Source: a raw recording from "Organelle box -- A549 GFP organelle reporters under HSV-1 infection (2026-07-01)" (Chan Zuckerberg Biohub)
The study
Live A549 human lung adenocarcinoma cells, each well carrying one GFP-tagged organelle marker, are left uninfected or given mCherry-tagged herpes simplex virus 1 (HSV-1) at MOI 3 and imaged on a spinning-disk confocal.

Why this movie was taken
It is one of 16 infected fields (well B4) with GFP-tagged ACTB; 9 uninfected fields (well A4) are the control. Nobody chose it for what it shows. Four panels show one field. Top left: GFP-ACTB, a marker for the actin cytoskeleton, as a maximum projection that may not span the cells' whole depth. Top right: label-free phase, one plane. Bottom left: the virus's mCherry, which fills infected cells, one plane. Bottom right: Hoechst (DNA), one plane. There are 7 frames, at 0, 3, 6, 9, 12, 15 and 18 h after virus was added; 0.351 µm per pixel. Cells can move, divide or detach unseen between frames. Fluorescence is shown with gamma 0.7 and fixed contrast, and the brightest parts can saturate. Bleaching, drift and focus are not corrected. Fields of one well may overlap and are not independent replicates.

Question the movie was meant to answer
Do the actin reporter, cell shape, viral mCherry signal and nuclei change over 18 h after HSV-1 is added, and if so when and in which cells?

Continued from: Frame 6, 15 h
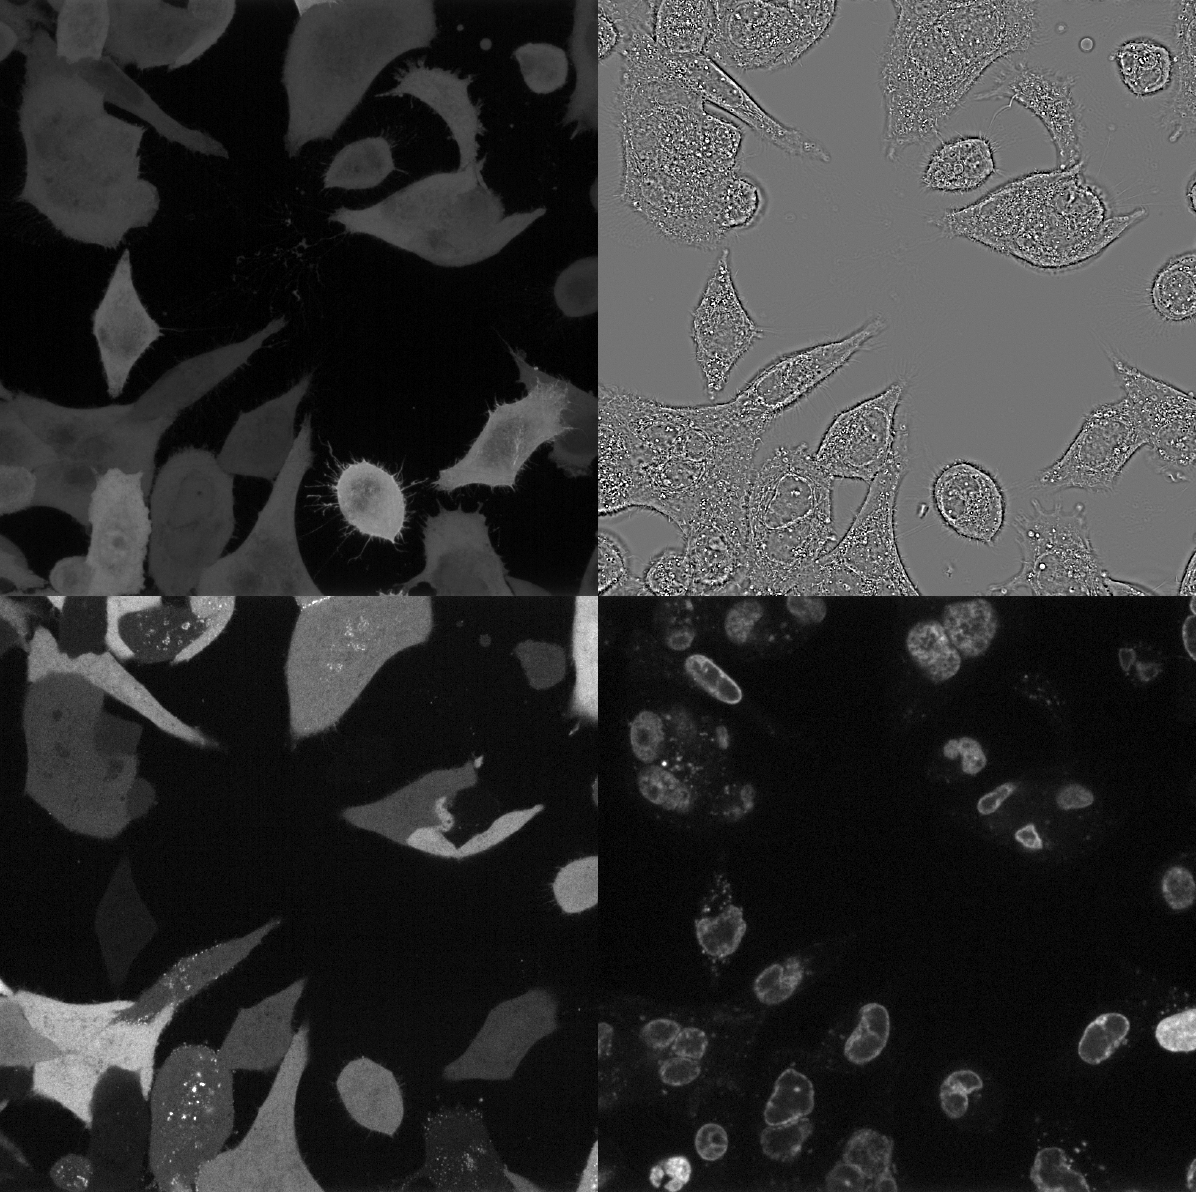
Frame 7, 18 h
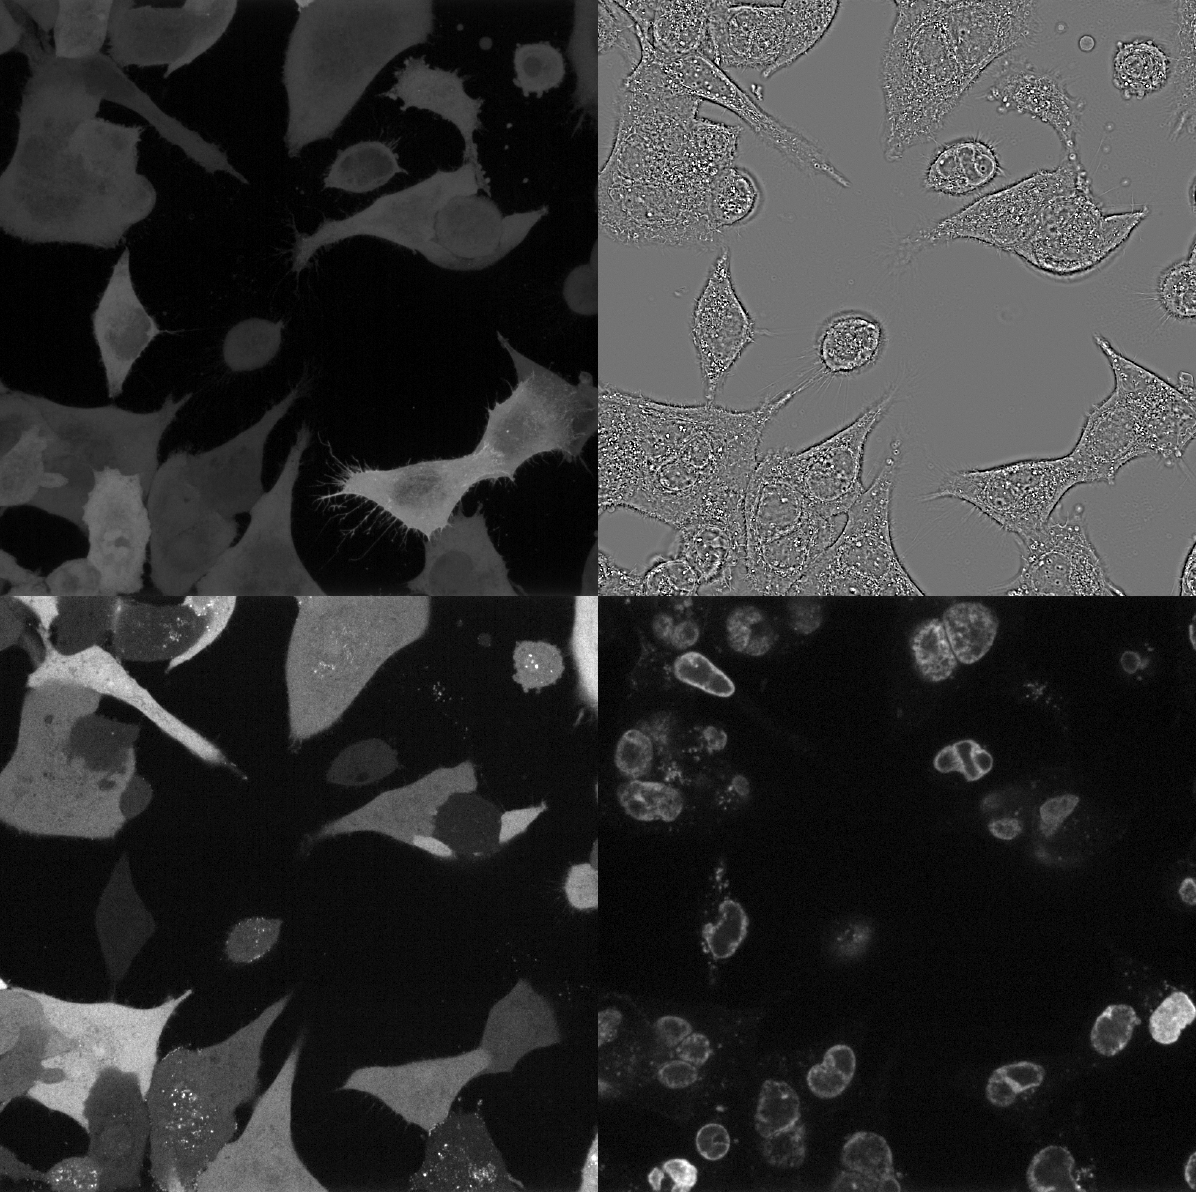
Infected cells are diverging late in infection: some respread while others detach or deteriorate. The teardrop cell flattens into a broad triangle, with branched retraction fibres behind one edge, and presses against its actin-bright neighbour. A sharp mCherry step still divides them, so they touch without mixing cytoplasm. The lower spindle has probably rounded and withdrawn from the joined body, on retraction fibres with a blurred nucleus.

The lens cell above the trio turns faintly mCherry-positive as its lobed nucleus opens into rimmed, dark compartments, so infection is still progressing in late cells. In the trio, a nearly negative round cell now overlaps the brighter ones, supporting overlap rather than fusion. The binucleate body and its neighbour overlap, but their mCherry already matched at 15 h, GFP-ACTB still steps down by about a third between them and puncta stay on one side, so they have probably not fused.

The small round cell blebs as its mCherry rises and its nucleus shrinks, and may be dying. The curved cell still lacks diffuse mCherry and has shown only Hoechst specks, with no nucleus in the imaged plane, since 6 h. It may be an anucleate fragment, which could not transcribe viral genes. Uninfected fields are now nearly confluent, whereas cells here cover only 44%, so respreading has not restored the layer.

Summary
A549 cells hold their shape by balancing actin tension against adhesion, while HSV-1 is known to express its genes in sequence and replicate in the nucleus. From 0 to 3 h the cells were mostly spread, remodelled their edges and showed no mCherry. By 6 h many had narrowed, retracted or rounded, often leaving actin-containing retraction fibres, and a few showed the first faint mCherry. By 9 h mCherry clearly filled several cells, and some nuclei had chromatin rims around dark interiors, consistent with replication compartments displacing host DNA, as known for HSV-1 (PMC6832731). From 12 to 18 h reporter signal rose and appeared in more cells, and more nuclei hollowed. The cells did not share one fate: some stayed flat, two bright-actin balls respread, some apparently fused, and a few blebbed. Actin-rich protrusions persisted at 18 h, so mCherry-positive cells could still build and rearrange actin. Expression was asynchronous; other work also finds great variation between cells, including abortive infection (PMC6570482).

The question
Yes, at the level of the wells. Viral mCherry is absent at 0 and 3 h, barely detectable at 6 h, distinct at 9 h, and above background over about 90% of cell area by 18 h; uninfected fields stay dark. Cell cover is 72–73% through 3 h, then falls to 51% at 6 h and 44% at 9 h, before most detectable mCherry, and stays there although single cells respread. In three uninfected fields it instead rises to 98–100%, with dividing cells and more nuclei, while nuclear number here barely changes. Retraction and lost growth are therefore linked to infection, but one well per condition cannot exclude a well effect, and early shape change does not track reporter cell by cell. Hoechst dims in both wells, faster here, so dimming alone is weak evidence; widespread hollowing with rims is distinctive of infected fields. GFP-ACTB per cell area falls about 31% here, against no more than 15% in uninfected fields, so bleaching alone is unlikely; virus-induced host shutoff is a plausible, untested cause.

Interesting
1. Some cells probably fuse. Three outlines with unequal GFP at 6 h become one multinucleate body with near-uniform GFP and mCherry at 9 h, and a dim and a bright cell become one of intermediate brightness. A second infected field shows a similar merger. I am fairly confident, although merging was unseen and binucleate cells existed at 0 h. HSV gB, gD and gH/gL suffice for cell–cell fusion, but large syncytia typify fusion-enhanced strains (PMC10892784), and this virus's strain is not stated. Mixing differently labelled cells, imaging every few minutes and blocking viral gB or gH would test it.

2. Nuclear remodelling and reporter level are uncoupled. The diamond cell keeps faint, slowly rising mCherry despite a hollowed nucleus at 12–18 h. The pattern is clear, but its cause is not; reporter delay or weak late expression is possible. ICP4 and ICP8 staining, with a viral polymerase inhibitor, could separate these.

3. Rounding is reversible. Two bright-actin cells are balls at 9 h, yet spread by 18 h as mCherry rises. Uninfected cells also round and respread, some with condensed chromosomes as they divide, but these two hollow their nuclei and do not divide. Temporary contractility or adhesion loss is therefore likelier than mitosis. Paxillin imaging and ROCK inhibition would test this.

